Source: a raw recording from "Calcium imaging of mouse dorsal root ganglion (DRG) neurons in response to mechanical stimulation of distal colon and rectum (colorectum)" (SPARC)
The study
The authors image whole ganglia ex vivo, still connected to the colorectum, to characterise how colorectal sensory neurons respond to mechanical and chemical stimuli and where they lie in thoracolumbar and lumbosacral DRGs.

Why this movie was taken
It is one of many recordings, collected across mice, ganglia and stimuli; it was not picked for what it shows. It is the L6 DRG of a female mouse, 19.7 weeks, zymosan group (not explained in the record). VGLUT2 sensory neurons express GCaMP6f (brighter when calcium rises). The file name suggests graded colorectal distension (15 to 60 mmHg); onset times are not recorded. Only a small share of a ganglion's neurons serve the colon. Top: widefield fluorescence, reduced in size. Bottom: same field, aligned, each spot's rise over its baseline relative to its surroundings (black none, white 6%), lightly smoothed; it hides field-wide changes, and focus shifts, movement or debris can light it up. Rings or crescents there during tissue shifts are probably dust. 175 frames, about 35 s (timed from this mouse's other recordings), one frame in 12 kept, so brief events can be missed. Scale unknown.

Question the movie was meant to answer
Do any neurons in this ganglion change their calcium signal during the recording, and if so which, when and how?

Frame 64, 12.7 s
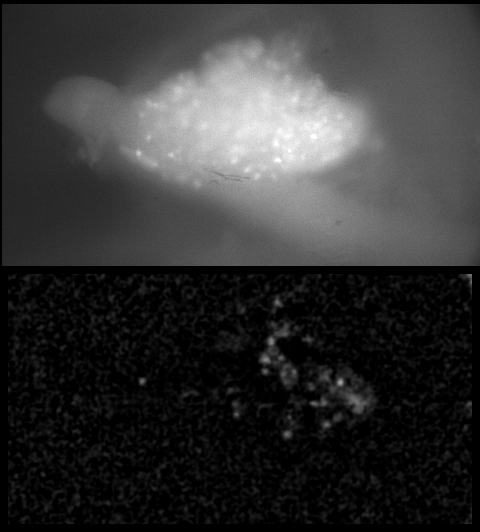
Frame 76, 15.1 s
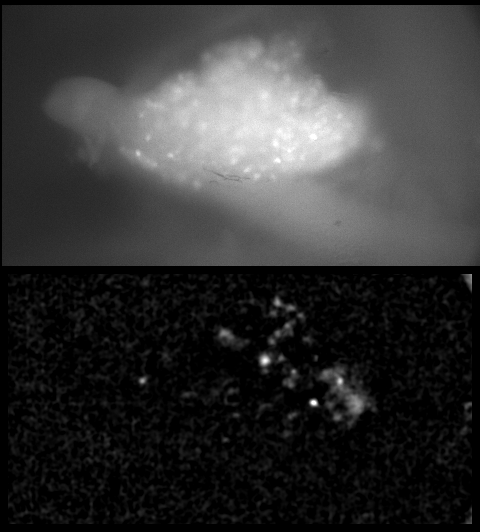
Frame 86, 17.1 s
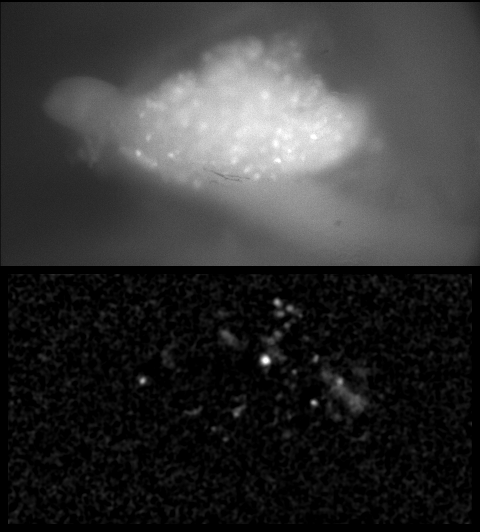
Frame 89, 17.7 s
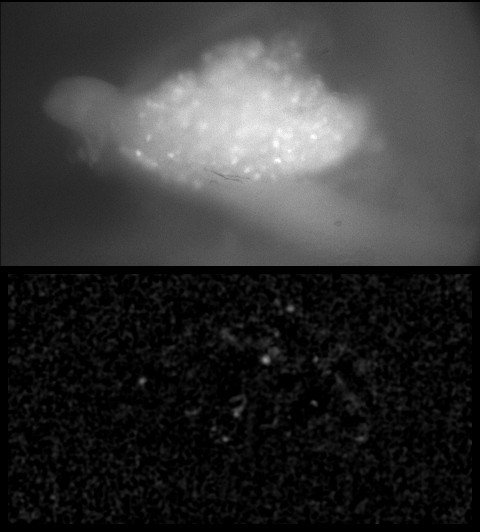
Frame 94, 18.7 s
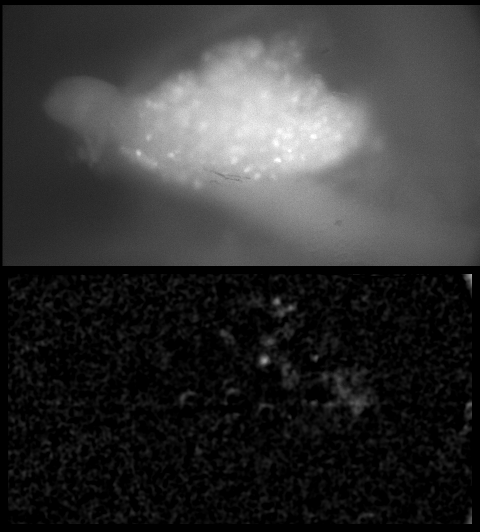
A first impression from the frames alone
One neuron's calcium gain grows across successive probable distension steps. The frames show no gain in the first displaced period, then about 4, 11 and 13% in the next three. The later rises continue after the tissue has settled, and the cell is still the clearest spot after the group has faded (30.6 to 32.4 s). Mechanosensitive afferents are known to code stretch intensity, so a high-threshold colorectal afferent is a reasonable inference. Repetition, sensitisation or larger tissue displacement at later steps could give the same ordering, and pressure was not recorded. The notes report that the cell was flat in another distension recording of this ganglion.

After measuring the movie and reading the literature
A pelvic sensory neuron brightens with each stretch
One of 11 responding spots in a mouse ganglion wired to the bowel stayed dark through the first probable stretch and then lit up more strongly in each of the next three, but it did not respond in the one other stretch recording of that ganglion.

First, what counts against the claim. The response was seen in 1 of 2 distension recordings of this ganglion, once, with pressure unrecorded and probably always ascending. Shuffled steps, back-labelling and depth imaging cannot be done on these files.

The L6 ganglion carries many of the mouse's colorectal stretch afferents. Here the tissue is displaced four times for about 5 s each, which fits the authors' 15, 30, 45 and 60 mmHg steps. That assignment is inferred.

One small soma, 1 of 11 responding spots, is silent in the first period and then rises by 1.9, 7.4 and 10.2% over its surroundings. The quoted 4, 11 and 13% match raw values that include field-wide brightening. The growth is nearly three times that of any other local maximum among 149, and its order holds for four background rings.

Movement is a poor explanation. Displacement is about equal in the last three periods, residual misalignment is smallest when the signal is largest, and a fit allowing for shift and defocus gives a larger gain. After regression on displacement and field brightness the growth remains. The soma keeps climbing after the tissue settles. Leftover calcium contributes, but the increments above each gap still rise. The signal is in the fluorescence itself, so the derived panel did not create it; thinning to one frame in 12 hides brief events but cannot make a ramp.

In the other distension recording the cell is flat, while most responders return. A different focal plane was the obvious excuse, but other small, sharp responders keep their width in both movies, and losing this signal would need a blur of about 6 pixels or more. Non-repetition may therefore be real. In one of two shear movies the spot also shows a late 3.7% excursion, matched or exceeded at 6 of 135 peaks.

Seen: stepwise growth in one cell. Untested: its cause and target. A high-threshold, intensity-related colorectal afferent remains the best reading at about 40%. Recruitment or sensitisation (about 30%) and coincident spontaneous activity (about 20%) are serious rivals.

The source group defines a class active only at 30-60 mmHg. The nearest paper opened, PMC6513768, puts 18.2% of L6 colorectal afferents in it with the same steps, and notes that signal magnitude gives a qualitative estimate of firing frequency. This female mouse is probably not in the 2021 paper's 12 males. The pattern is ordinary; what is left as new is one cell's trace and its failure to repeat.

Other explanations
1. Recruitment, repetition or sensitisation, so that gain follows step number or history rather than pressure: about 30%. For: silent in one staircase and growing in the other; climbs within steps. Against: the order of the two recordings is unknown; no other spot grows as much.
2. Spontaneous or non-colonic activity that coincided with the steps: about 20%. For: flat in Lyr1_2d; late shear event. Against: it falls in the gaps and rises again with steps 3 and 4.
3. Movement or gradual focus change revealing a bright cell: about 7%. Against: equal displacement in steps 2-4, smallest residual shift at the largest signal, gain kept after regressors. Slow z drift is not excluded.
4. Carry-over of calcium: a contributor, not sufficient. Gap baselines are 0.4, 2.4, 4.5%, yet increments above them rise, about 2.7, 9.7, 11.5%.
5. Processing: the signal is in the top fluorescence panel itself, so the derived lower panel did not create it. Keeping 1 frame in 12 can hide brief events and spikes but cannot make a multi-second ramp. Ring subtraction may create the slightly negative step 1. Widefield blur could mix in a neighbour above or below.

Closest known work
Nearest: PMC6513768 (opened; Guo et al. 2019). Same: ex vivo colorectum-DRG preparation, GCaMP6f, L6, ascending 15-60 mmHg steps; HT-muscular cells are 18.2% of L6 colorectal afferents; the Figure 3B caption describes graded-distension traces; signal magnitude gives a qualitative estimate of firing frequency. Differs: class counts, no per-cell gain across steps and no zymosan group in the passages read.
PMC7991386 (opened): same classes and protocol, TL and LS ganglia.
PMC6288476 (review of colorectal spinal afferents) and PMC3791392 (imaging of stretch-activated endings in mouse colon): seen in search only, not opened.
Left as new: only the trace of this one cell and its failure to repeat.

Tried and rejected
My first reading, that the cell was simply out of focus in Lyr1_2d, is now weakened: shared responders keep similar widths and amplitudes in both movies. Misidentification there: a search within 6 px found only edge values of 1.1-2.9% at other positions, and a larger aperture gave -0.8 to -1.3%. A fitted spot in Lyr1_2d drifted to the edge of its search range with negative amplitude. An equal silent-then-growing profile in other main-movie cells: none; (225,66) is silent in step 1 then plateaus at about 4%. Growth of the whole population: rejected. Unusually slow decay: rejected. The first sub-pixel script failed on a library argument and was rerun.

